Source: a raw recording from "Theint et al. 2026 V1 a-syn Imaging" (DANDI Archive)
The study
Lewy body dementias involve alpha-synuclein aggregates in cortical neurons and impaired visual perception. Thy1-jRGECO1a mice were injected in primary visual cortex (V1) with alpha-synuclein pre-formed fibrils, which seed aggregates, or a control solution, then imaged awake through a cranial window over the following months.

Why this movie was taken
It is one of many recordings of spontaneous or grating-evoked activity, collected to compare groups and times; it was not chosen for what it shows. Mouse 693, awake and head-fixed, faces a black screen 6 months after injection; the file does not say which injection it got. Upper layers of V1. jRGECO1a is a red calcium indicator that brightens in neurons and their processes when they fire; aggregates are not reported. Left: fluorescence, fixed contrast. Right: dF/F in the same field against each pixel's 30th percentile in this clip, black 0% to white +71%; faint flickering grain is photon noise. Pixels 1.1 µm, each panel about 410 µm wide. 150 frames, 0-59.6 s, 0.4 s each (four 10 Hz frames averaged, so brief events are blurred), from the middle of a 3000-frame recording. Rigidly aligned; motion in depth remains; bleaching uncorrected. No stimulus events are listed.

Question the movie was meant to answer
Which neurons and processes are spontaneously active without a visual stimulus, when, and how strongly?

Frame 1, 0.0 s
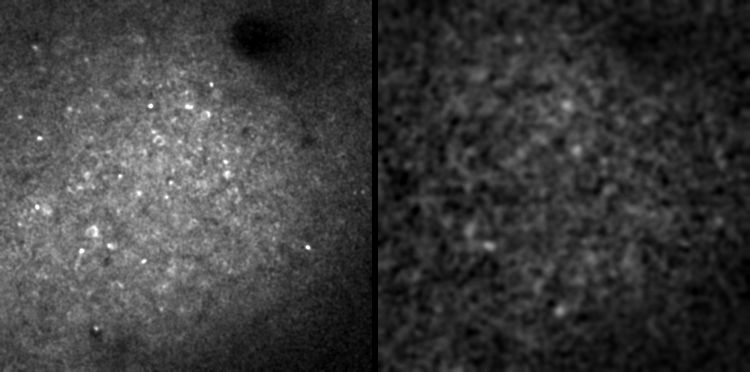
Upper-layer V1 here is a dense mesh of axons and dendrites with neuronal cell bodies scattered through it. Thy1 drives jRGECO1a mainly in excitatory pyramidal neurons. When such a neuron spikes, calcium enters through voltage-gated channels and the indicator brightens within tens of milliseconds, then fades; in V1 of Thy1-jRGECO1a mice, somatic signals halved in about 0.11-0.18 s (PMC6181368). Without a stimulus, V1 still fires, driven by recurrent cortical input, thalamic input and arousal. The study asks whether seeded alpha-synuclein aggregates alter this activity, but this mouse's injection is unknown and aggregates are invisible here.

The neuropil is collectively raised, about 11% above its clip baseline, so many axons and dendrites may be active together, though one frame cannot show why. Few somata join in: a handful of soma- or process-sized spots stand modestly above it, including a ring-shaped cell and its compact bright neighbour, suggesting sparse firing or tails of earlier events.

Somata show as rings because the indicator is largely excluded from the nucleus. The small, very bright puncta probably include indicator stored in lysosomes, where it no longer responds (PMC4846379), so brightness alone does not mean firing. The large dark area is probably a blood vessel or its shadow.

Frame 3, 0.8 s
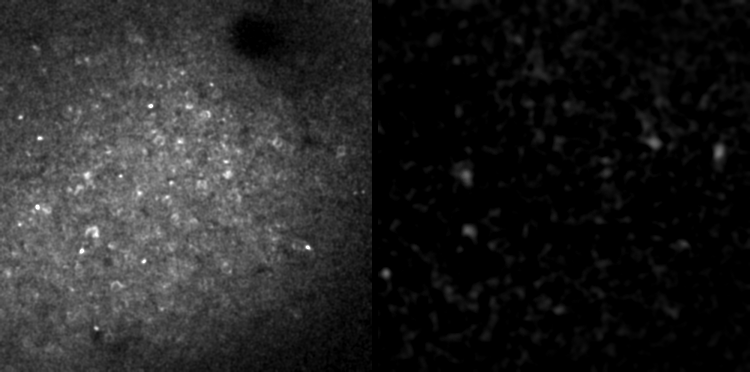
Two neurons to the right of the centre, about 70 µm apart, probably fired bursts within the same 0.4 s. Neither stood out at the start. Both then brightened strongly at 0.4 s, one ring-shaped soma passing the top of the dF/F scale, while most of the surrounding tissue looked the same, which favours calcium entry over movement. By 0.8 s both are well down but still raised, as expected while calcium is cleared and jRGECO1a unbinds it. Shared input could explain the coincidence, but one pairing cannot show it.

The neuropil falls across the whole field by 0.8 s, from about 10% to baseline. The fixed bright puncta do not dim with it, and in this mouse line the indicator can release calcium within 0.4 s, so a real drop in the activity of many axons and dendrites is the more likely cause; a depth shift should have changed the anatomy too.

Two left-hand cells, one of them the ring-shaped soma from the start, stand out more clearly at 0.8 s mainly because the neuropil around them has dropped. Both were already faintly raised at 0.0 s, so they need not have just fired.

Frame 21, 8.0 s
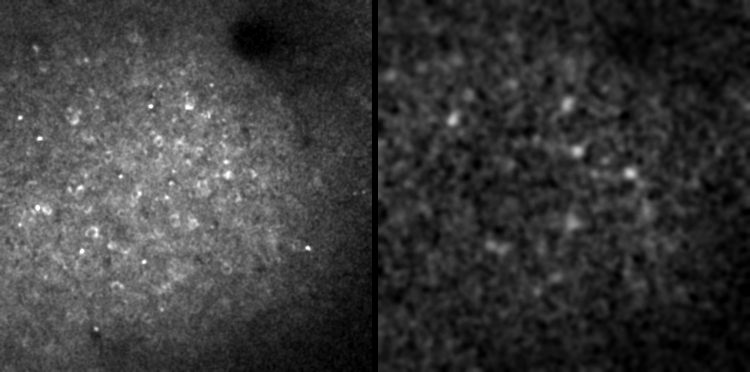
The network's sparse firing passes from one small set of neurons to another. The earlier pair's calcium signal is essentially gone by 2.0 s, when the whole field is dim. The left-hand soma already raised at 0.8 s falls back by then, and its site brightens again from 3.2 to 6.0 s, most at 4.4 s, before becoming faint at 6.8 s, probably from renewed bursts. A neighbour below it comes on at 3.2 s and stays raised until 6.4 s, strongest at 5.6 s, as repeated spikes replenishing calcium would do.

Three upper-central neurons fire around one another. Two are raised at 5.6 s with a weaker third; by 6.0 s the first has faded while the second has become the strongest signal in the field. At 8.0 s that second neuron and the third, about 52 µm apart, are raised together, with several other scattered cells, while the first stays dim. Such divergence between close neighbours favours cell-specific firing over movement, and the returning pair hints at shared input.

Neuropil rises from 3.2 s, dips at 4.8 and 6.8 s and reaches about 10% at 8.0 s. In V1, such swings reflect many axons and dendrites and are coherent over at least 200 µm (PMC5519560). The fixed puncta do not follow them, so shared input or arousal explains them better than shifts in depth.

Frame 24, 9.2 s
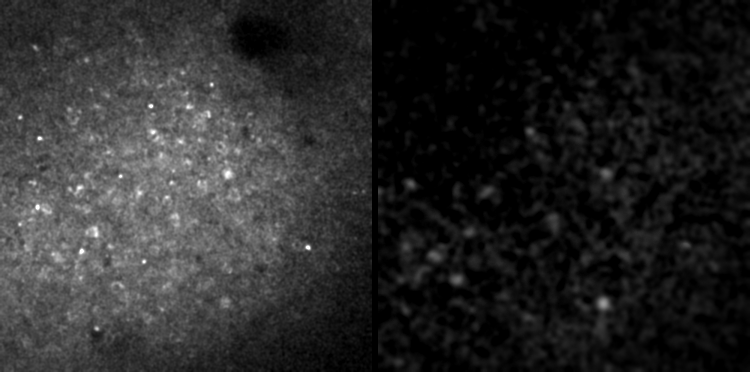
The sparse firing moves on again as the group active at 8.0 s breaks up. Its upper-central neuron stays bright at 8.4 s while the neuropil and most of its companions fall, so it probably fired a longer burst; its calcium then clears, leaving it weaker by 8.8 s and nearly gone by 9.2 s. The left-hand member has almost vanished by 8.4 s, which clearance alone could produce, since the indicator's signal can halve two or three times within 0.4 s in this mouse line.

Three lower-left cells rise at 8.8 s. One fills in its ring, which could mean firing or a section passing beside its nucleus. At 9.2 s these have faded, and a lower neuron, previously indistinct, becomes the strongest signal, probably a new burst.

The neuropil drops sharply by 8.4 s and is lower still at 9.2 s, when it is lost from the upper left but survives elsewhere. Bright puncta at upper left are also slightly dimmer then, so a small tilt or depth shift may add to this uneven loss. It could equally be local silence among axons and dendrites there, and it does not undo the earlier swings as signs of shared activity.

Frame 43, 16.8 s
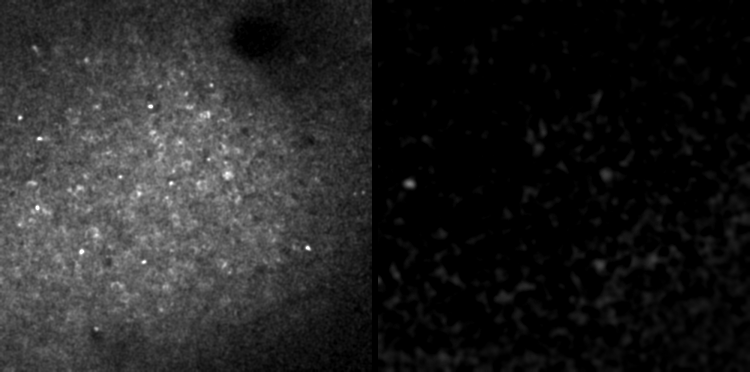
V1 still shows sparse, staggered activity, now with two neurons at the far right brightening together. The lower neuron from 9.2 s is no longer distinct at 10.4 s, when a central neuron peaks beside a neighbour that was already raised at 10.0 s; by 11.6 s only the neighbour remains, weakly. The upper neuron seen at 5.6 s then brightens at 11.2-11.6 s while nearly the whole field is dim, still shows at 12.0 s and is gone by 12.8 s, a clear candidate for a burst.

At 14.0 s two right-margin structures, about 47 µm apart, light up in the same frame, one of them still raised at 14.4 s. Shared input could explain this. Another upper-central cell is raised at 15.6 s.

A small left-hand structure is raised steadily from 11.6 to about 14.0 s, through low and high neuropil alike, is lost at 14.8 s, and strengthens from 16.4 s. Keeping its level while the neuropil swings favours repeated firing over movement.

Neuropil peaks at 10.0, 13.6-14.0 and 15.2 s and falls to baseline at 11.6, 14.4, 16.0 and 16.8 s. The soma right of centre rises and falls with it, while fixed puncta do not, which makes shared activity likelier than a change of focus.

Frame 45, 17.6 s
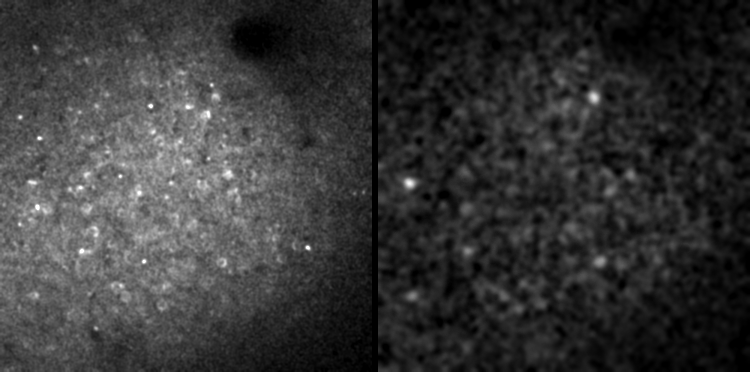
A few neurons rise from the dim field at 16.8 s, each at its own pace. The clearest is the upper neuron near the probable vessel that also fired at 11.2-11.6 s. Only a faint, elongated signal marks its site at 16.8 s, but it becomes a compact spot at 17.2 s and is the strongest central signal by 17.6 s, consistent with calcium building up over a short run of spikes. A spot just below it is raised only at 17.2 s, so it was probably a brief burst. A ring-shaped lower-right cell and a lower-left one also strengthen by 17.6 s.

The neuropil recovers in two steps, to about 8% by 17.6 s. Somatic rings sharpen at the same time, as they would if calcium rose in cytoplasm around nuclei that exclude the indicator, and the anatomy otherwise hardly changes, so renewed network activity explains the recovery better than a depth shift.

The small left-hand structure keeps brightening, from about 30% above its surroundings at 16.8 s to about 50% at 17.6 s, whether neuropil is low or high. That climb makes sustained firing the likelier reading.

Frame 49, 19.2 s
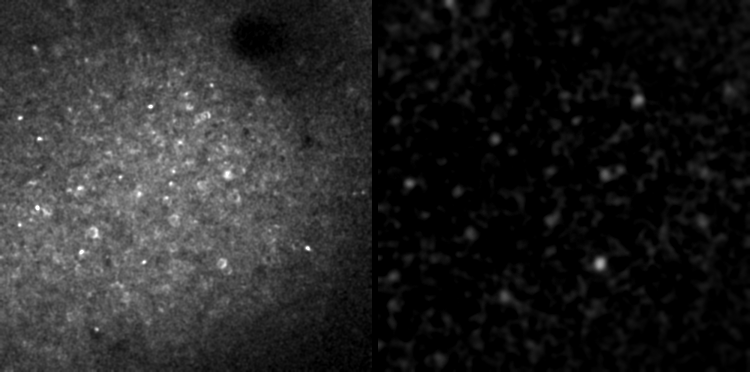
Two structures at the right margin, about 50 µm apart, probably fired together, as they did at 14.0 s. Both were indistinct at 17.6 s and strongly raised at 18.0 s, the lower one elongated. The upper fades through 18.4 s and is gone by 18.8 s, while the lower partly fades, brightens as a compact spot at 18.8 s, then nearly vanishes, suggesting a second burst. Coming on together twice strengthens the case for shared input, or for two parts of one cell.

The soma right of centre also peaks at 18.0 s and declines over about 1.2 s, slower than one burst should clear, so some spiking probably continued. A lower-left cell peaks at 18.4 s. The upper neuron of 17.6 s has lost most of its signal by 18.0 s, as clearance in this mouse line allows.

The ring-shaped lower-right cell weakens at 18.0 s as a neighbour appears, then strengthens from 18.8 s. The small left-hand structure stays near or above the top of the dF/F scale until 18.8 s, then falls by 19.2 s; raised from 16.4 s, it has probably spiked repeatedly for over 2 s.

Neuropil stays high from 18.0 to 18.8 s and falls to baseline by 19.2 s without a matching loss of the fixed puncta, so collective activity probably dropped.

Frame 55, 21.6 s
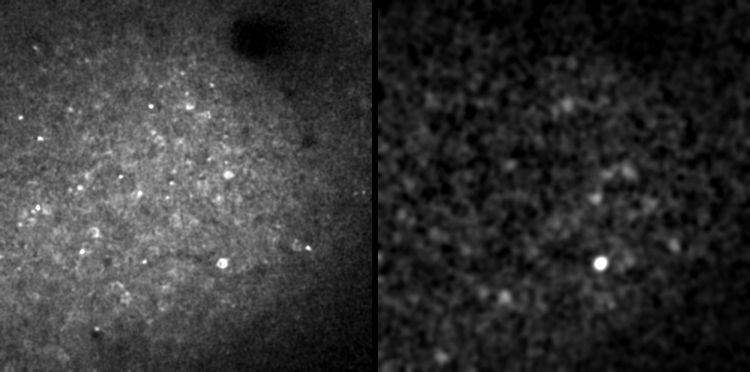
One lower-right neuron dominates this interval, firing at least one strong burst by 21.6 s, and a lower-left neuron about 110 µm away is active alongside it. The ring-shaped lower-right soma, already raised at 19.2 s, peaks at 19.6 s, weakens at 20.0 s and almost disappears at 20.4 s. It returns at 20.8-21.2 s, then brightens past the top of the dF/F scale, as renewed spiking adding calcium faster than the cell clears it would do.

The lower-left cell, raised since 18.4 s, follows a flatter course: it dips mildly at 20.4 s, recovers at 20.8 s and holds nearly steady through 21.6 s while the ring surges. More than 3 s of signal suggests repeated spiking. The dip they share could reflect common input; the surrounding anatomy did not shift noticeably then, and only one of them surges at the end, so movement is an unlikely cause. This makes firing the likelier reading of the ring's earlier rises too.

The ring's first peak came with neuropil low, but its surge at 21.6 s coincides with a neuropil rise from about 3% to 7%, so that burst may ride on wider network activity. A few weaker spots near the soma right of centre at 21.6 s are too new to judge.

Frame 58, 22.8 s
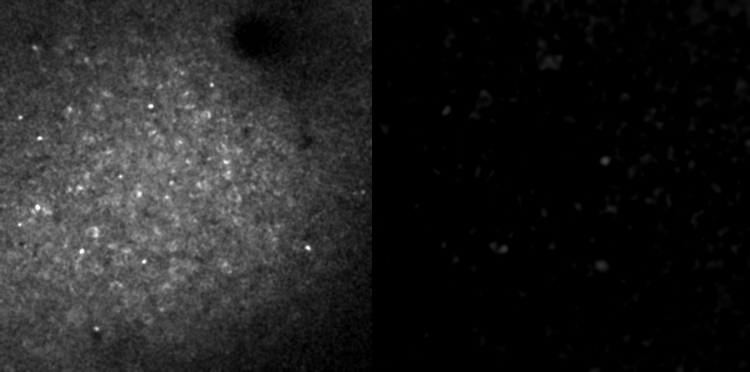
Two neurons about 110 µm apart, firing in staggered fashion, carry most of the signal. The lower-right neuron still exceeds the dF/F scale at 22.0 s, so its burst probably lasted into that frame or ended just before it. A lower-left soma, indistinct at 21.6 s and distinct from the weaker cell roughly 50 µm below it, brightens strongly at 22.0 s while the first is still high, probably starting its own burst. It stays bright at 22.4 s as the first fades, then both are faint by 22.8 s, as calcium clearance would produce. The offset gives no sign of a simultaneous drive.

A central spot raised only at 22.0 s, and upper structures near the probable vessel that appear at 22.4 s, are less certain. The weak spots near the soma right of centre did not last.

Neuropil rises briefly at 22.0 s, then collapses by 22.8 s. The bright soma right of centre also disappears from resting fluorescence, so a depth shift probably contributes and exaggerates the final fall of both neurons.

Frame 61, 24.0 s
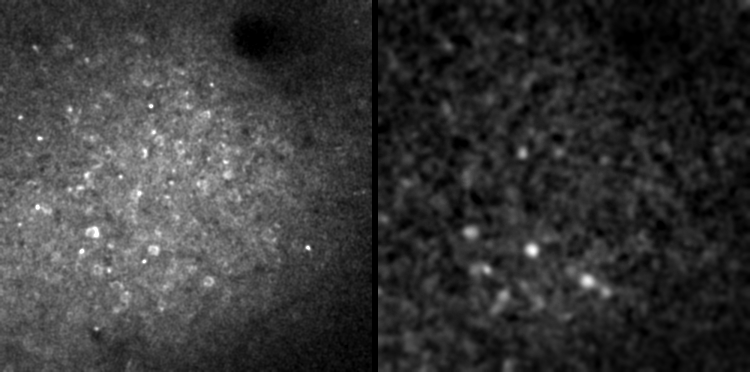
V1's sparse firing passes to new cells as the field recovers. An upper-central neuron, the same site that peaked at 10.4 s, is already raised at 23.2 s, exceeds the dF/F scale at 23.6 s while neuropil falls, then weakens by 24.0 s. That rise against the background and decline within 0.4 s favour a brief burst. A ring-shaped lower-left soma follows a slower course, strongest at 23.6 s and still raised at 24.0 s, perhaps because it keeps spiking.

Two lower neurons about 70 µm apart, both indistinct at 23.6 s, then brighten strongly together at 24.0 s, one with a weaker neighbour. Neither matches the lower-right neuron that dominated at 21.6 s. Shared input could explain their coincidence. Other rings sharpen nearby in the resting fluorescence, as they would if calcium rose in several cells at once, and the anatomy shows no abrupt shift in this frame, so tissue moving into focus is possible but less likely. Their size relative to the modest neuropil rise favours real firing; their decay will help decide.

Neuropil returns at 23.2 s, dips at 23.6 s and rises again, without tracking the individual cells.

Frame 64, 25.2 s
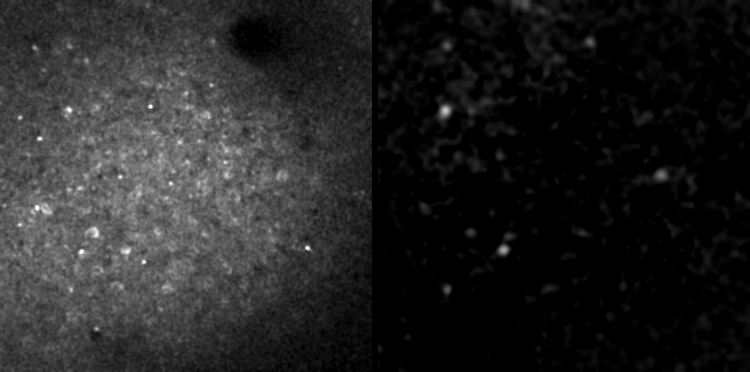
Two lower-left neurons about 40 µm apart probably fire in turn. The first was only weakly raised at 24.0 s, exceeds the dF/F scale at 24.4 s and has lost half its signal by 24.8 s. By then its upper-right neighbour, indistinct at 24.4 s, has surged past the scale, and it is still moderately raised at 25.2 s. The ring-shaped soma above them strengthens slightly at 24.4 s and then fades by 25.2 s. One cell rising as another falls, 40 µm away, does not look like a shared shift in focus.

The two lower neurons that brightened together at 24.0 s fall to about a third of their signal by 24.4 s and are gone by 24.8 s, while neuropil stays up until 24.4 s. In this mouse line jRGECO1a can clear that fast, so their joint burst remains likely and shared input remains possible.

An upper-left spot builds from 23.2 s to become the strongest signal as neuropil collapses by 25.2 s. A right-hand ring sharpens then too. Because several structures that were faint before now stay visible together, the focal plane is probably drifting slowly, and part of both rises may be entry into focus. Neuropil survives best at upper left.

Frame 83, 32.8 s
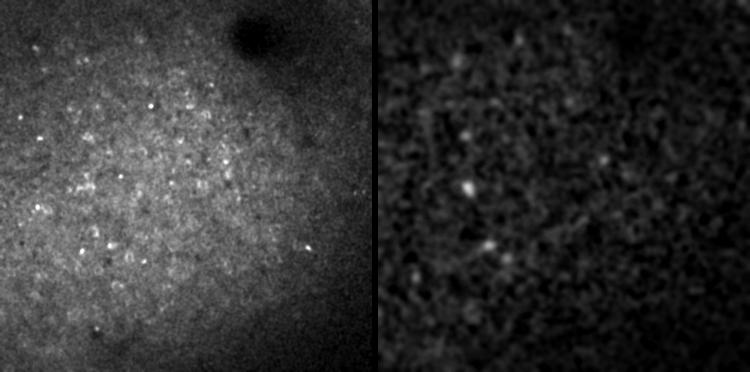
After a near-silent moment at 26.4-26.8 s, V1's sparse firing returns in small groups. The lower-left ring-shaped soma that fired at 24.4 s is raised again from 27.2 s and stays near or past the top of the dF/F scale from 28.0 to 29.6 s, as repeated spiking would do. A focal plane that settled around 25-28 s makes it easier to see, but in that plane it was dark at 26.4 s, so firing sets its brightness. A left-hand spot peaks at 28.8 s, and the right-hand ring is strongly raised from 28.4 s; both are weak by 30.4 s.

An upper-central neuron, the one from 23.6 s, passes the scale at 30.0 s, stays strong through 31.6 s even while the field is dim, and is weak by 32.8 s, a sustained bout of about 2.5 s. An upper-left pair, overlapping the site active at 25.2 s, is raised at 30.4 s.

The left-hand signal is really two spots about 13 µm apart. The upper peaks at 28.8 s and returns at 31.6-32.0 s; the lower comes on at 30.0 s and is still strong at 32.8 s, probably from repeated spiking. They could be neighbouring cells or parts of one neuron.

Focus drifts back between 28.8 and 32 s, when the right-hand ring fades. By 32.8 s neuropil has risen and two lower-left spots appear.

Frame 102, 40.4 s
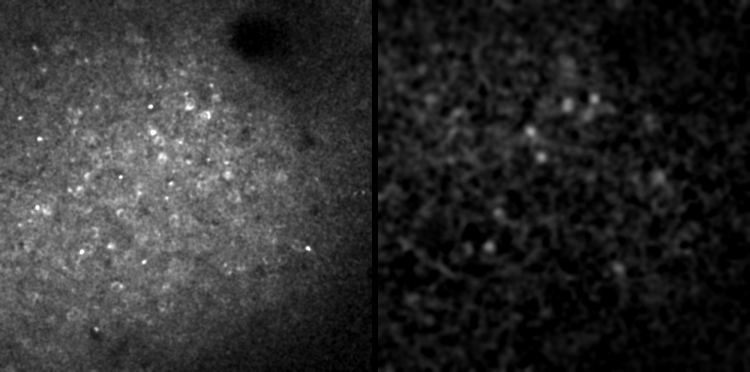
V1's activity stays sparse, but upper-central neurons now fire together repeatedly. At 34.4 s two of them about 52 µm apart, the pair raised together at 8.0 s, both pass the dF/F scale as neuropil peaks; they stay bright at 34.8 s, when a third, about 65 µm from one of them, joins. At 35.2 s only weak tails remain. At 40.4 s four upper-central cells rise together, including that third neuron and one of the pair. Shared input is a plausible cause, since neighbours keep being recruited within the same 0.4 s.

The lower left-hand spot stays strong until 33.6 s and then fades. At 36.0 s a round soma below it passes the scale and decays by 36.8 s, when a curved chain roughly 45 µm long lights up above it, gone by 38.0 s. The ends peak 0.8 s apart, which favours neighbouring cells; one cell with an active process remains possible.

At 35.6 s the central neuron that fired at 30.0-31.6 s bursts again. The lower-left pair from 32.8 s comes and goes with the neuropil, disappearing at 35.2 s and returning at 36.8 s. At 38.0 s only one remains, strongly raised, which favours cell-specific firing. Focus is steady here, so the neuropil's collapse at 39.2 s is probably a real drop in activity.

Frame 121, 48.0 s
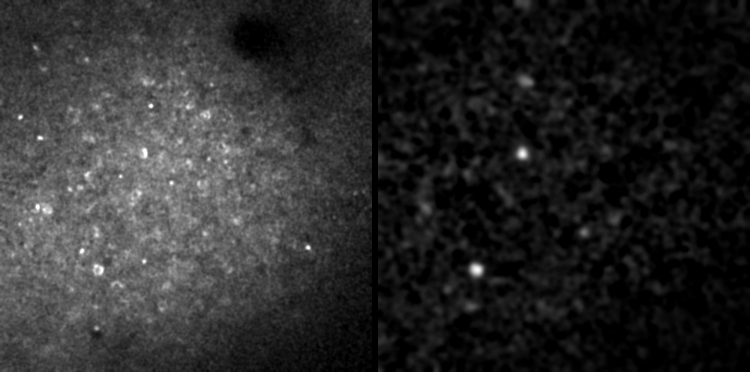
One lower-left neuron sustains the longest activation yet, and others around it fire in bouts. Its ring-shaped soma, the one that fired at 24.4 and 27.2-29.6 s, is indistinct at 42.8 s and then stays at or near the top of the dF/F scale from 43.2 to 46.8 s, through the neuropil collapse at 45.6 s. It falls to about 30% at 47.6 s and recovers by 48.0 s. Spikes repeatedly replenishing calcium explain this better than one burst. Its onset coincides with a drift of the focal plane back to that of 25-28 s, which makes it easier to see, but its dip while that plane largely persists shows changing calcium.

Two left-hand somata about 80 µm apart pass the scale together at 42.0-42.4 s; one flares again only at 46.8 s. A cell near the soma right of centre is strong from 43.2 to 44.8 s, and both it and the right-hand ring drop sharply at 45.2 s. The central neuron of 35.6 s bursts at 44.8, 46.0 and 46.8 s, is nearly silent at 47.6 s and fires again at 48.0 s.

The loose upper-central group is bright at 40.8 s with neuropil at baseline, drops to one cell at 41.6 s, returns with a fifth at 42.8 s and is gone by 44.0 s. Recurring at both low and raised neuropil favours shared input to these cells.

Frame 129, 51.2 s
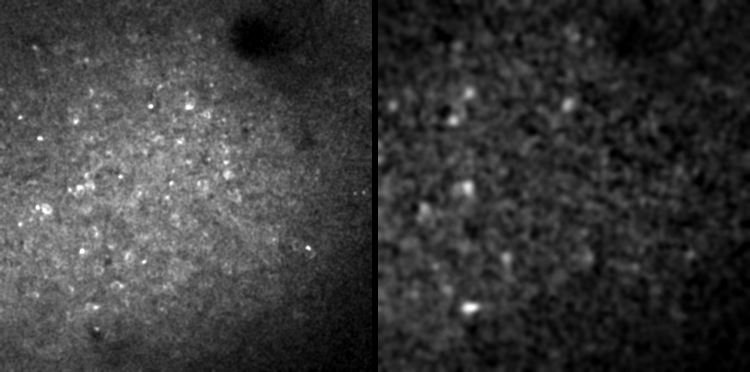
The longest activation so far ends while the central neuron keeps bursting. The lower-left ring-shaped soma is still near the top of the dF/F scale at 48.4 s, is only moderately raised at 49.2 s and keeps just a weak remnant at 49.6 s. Because the rest of the field recovers at that moment, its spiking probably stopped and calcium cleared, although focus was drifting back and may have softened the end. The central neuron, on since 48.0 s, stays raised through the near-total neuropil collapse at 49.2 s, is at or near the top of the scale at 49.6-50.0 s, dips at 50.4 s, rises again at 50.8 s and is weak by 51.2 s, suggesting renewed spiking within one bout.

The left-hand pair 13 µm apart, seen around 30 s, takes turns again. The upper spot is strong at 50.0 s with a faint tail, about 45 µm long together, that could be an active process; by 51.2 s the lower spot carries the signal. Matching sites on both occasions favours two structures firing separately over tissue movement.

A lower-left neuron, distinct from the fading ring, is raised at 49.6 s, dips at 50.4 s, then surges by 51.2 s, probably from renewed firing. The upper-central neuron from 34.4 s appears at 48.4 and 51.2 s, suggesting repeated brief activity.

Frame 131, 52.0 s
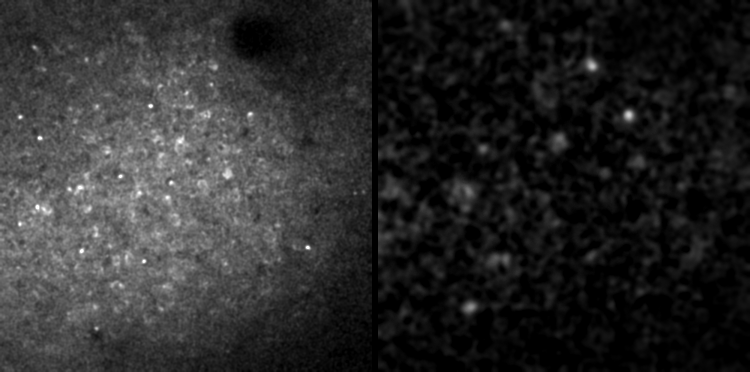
V1's sparse firing moves from left-hand cells toward the probable vessel as the neuropil falls from about 10% to 3%. The lower-left neuron that surged at 51.2 s loses much of its signal by 51.6 s but holds a compact remainder at 52.0 s while neuropil keeps falling; with an indicator this fast, a few further spikes probably sustain it. A left-hand soma stays strong at 51.6 s, then fades to a faint, broader patch with a ring-like outline, as calcium clears or the section through the cell changes.

Near the vessel, one structure brightens at 51.6 s and weakens slightly by 52.0 s, when another about 65 µm away rises. Both increase against falling neuropil, which suggests staggered bursts. Each also shows as a compact spot in the resting fluorescence only while it is raised, and the upper-central neuron of 51.2 s disappears in the same way. Firing would do this by itself, because an active cell brightens in both views. Tissue moving through focus cannot be excluded for any single spot, but the wider anatomy hardly changes over these frames, so it is not needed to explain the neuropil's fall.

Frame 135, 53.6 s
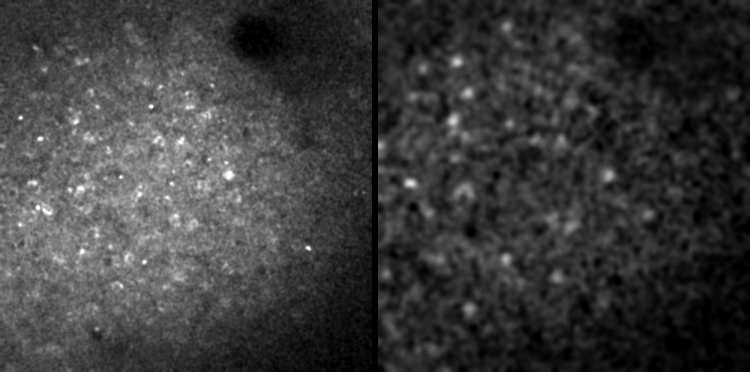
The lower-left neuron carried over from 51.2 s probably fires again, so its remainder at 52.0 s was not simply calcium clearing. Its soma holds at 52.4 s, brightens at 52.8 s as neuropil reaches its minimum, and is strongest at 53.2 s before falling back by 53.6 s. A second neuron about 65 µm away is bright at 52.4-52.8 s, also against the dim field. It drops by more than half at 53.2 s, just as the first peaks, and partly returns at 53.6 s; opposite changes so close together favour separate firing.

As neuropil recovers, three upper-left spots spanning about 45 µm are raised at 53.2 s. The strongest loses most of its signal within 0.4 s while the uppermost brightens. jRGECO1a clears fast enough in this mouse line for that to be a brief burst ending as another cell fires. The small left-hand structure that was active around 17-19 s comes on at 53.2 s and stays strong.

By 53.6 s more spots appear, the soma right of centre brightens and neuropil reaches about 10%. Rings sharpen across the field, as they would if calcium rose in many cells, while the fixed puncta keep their brightness, so this is probably a broad rise in activity.

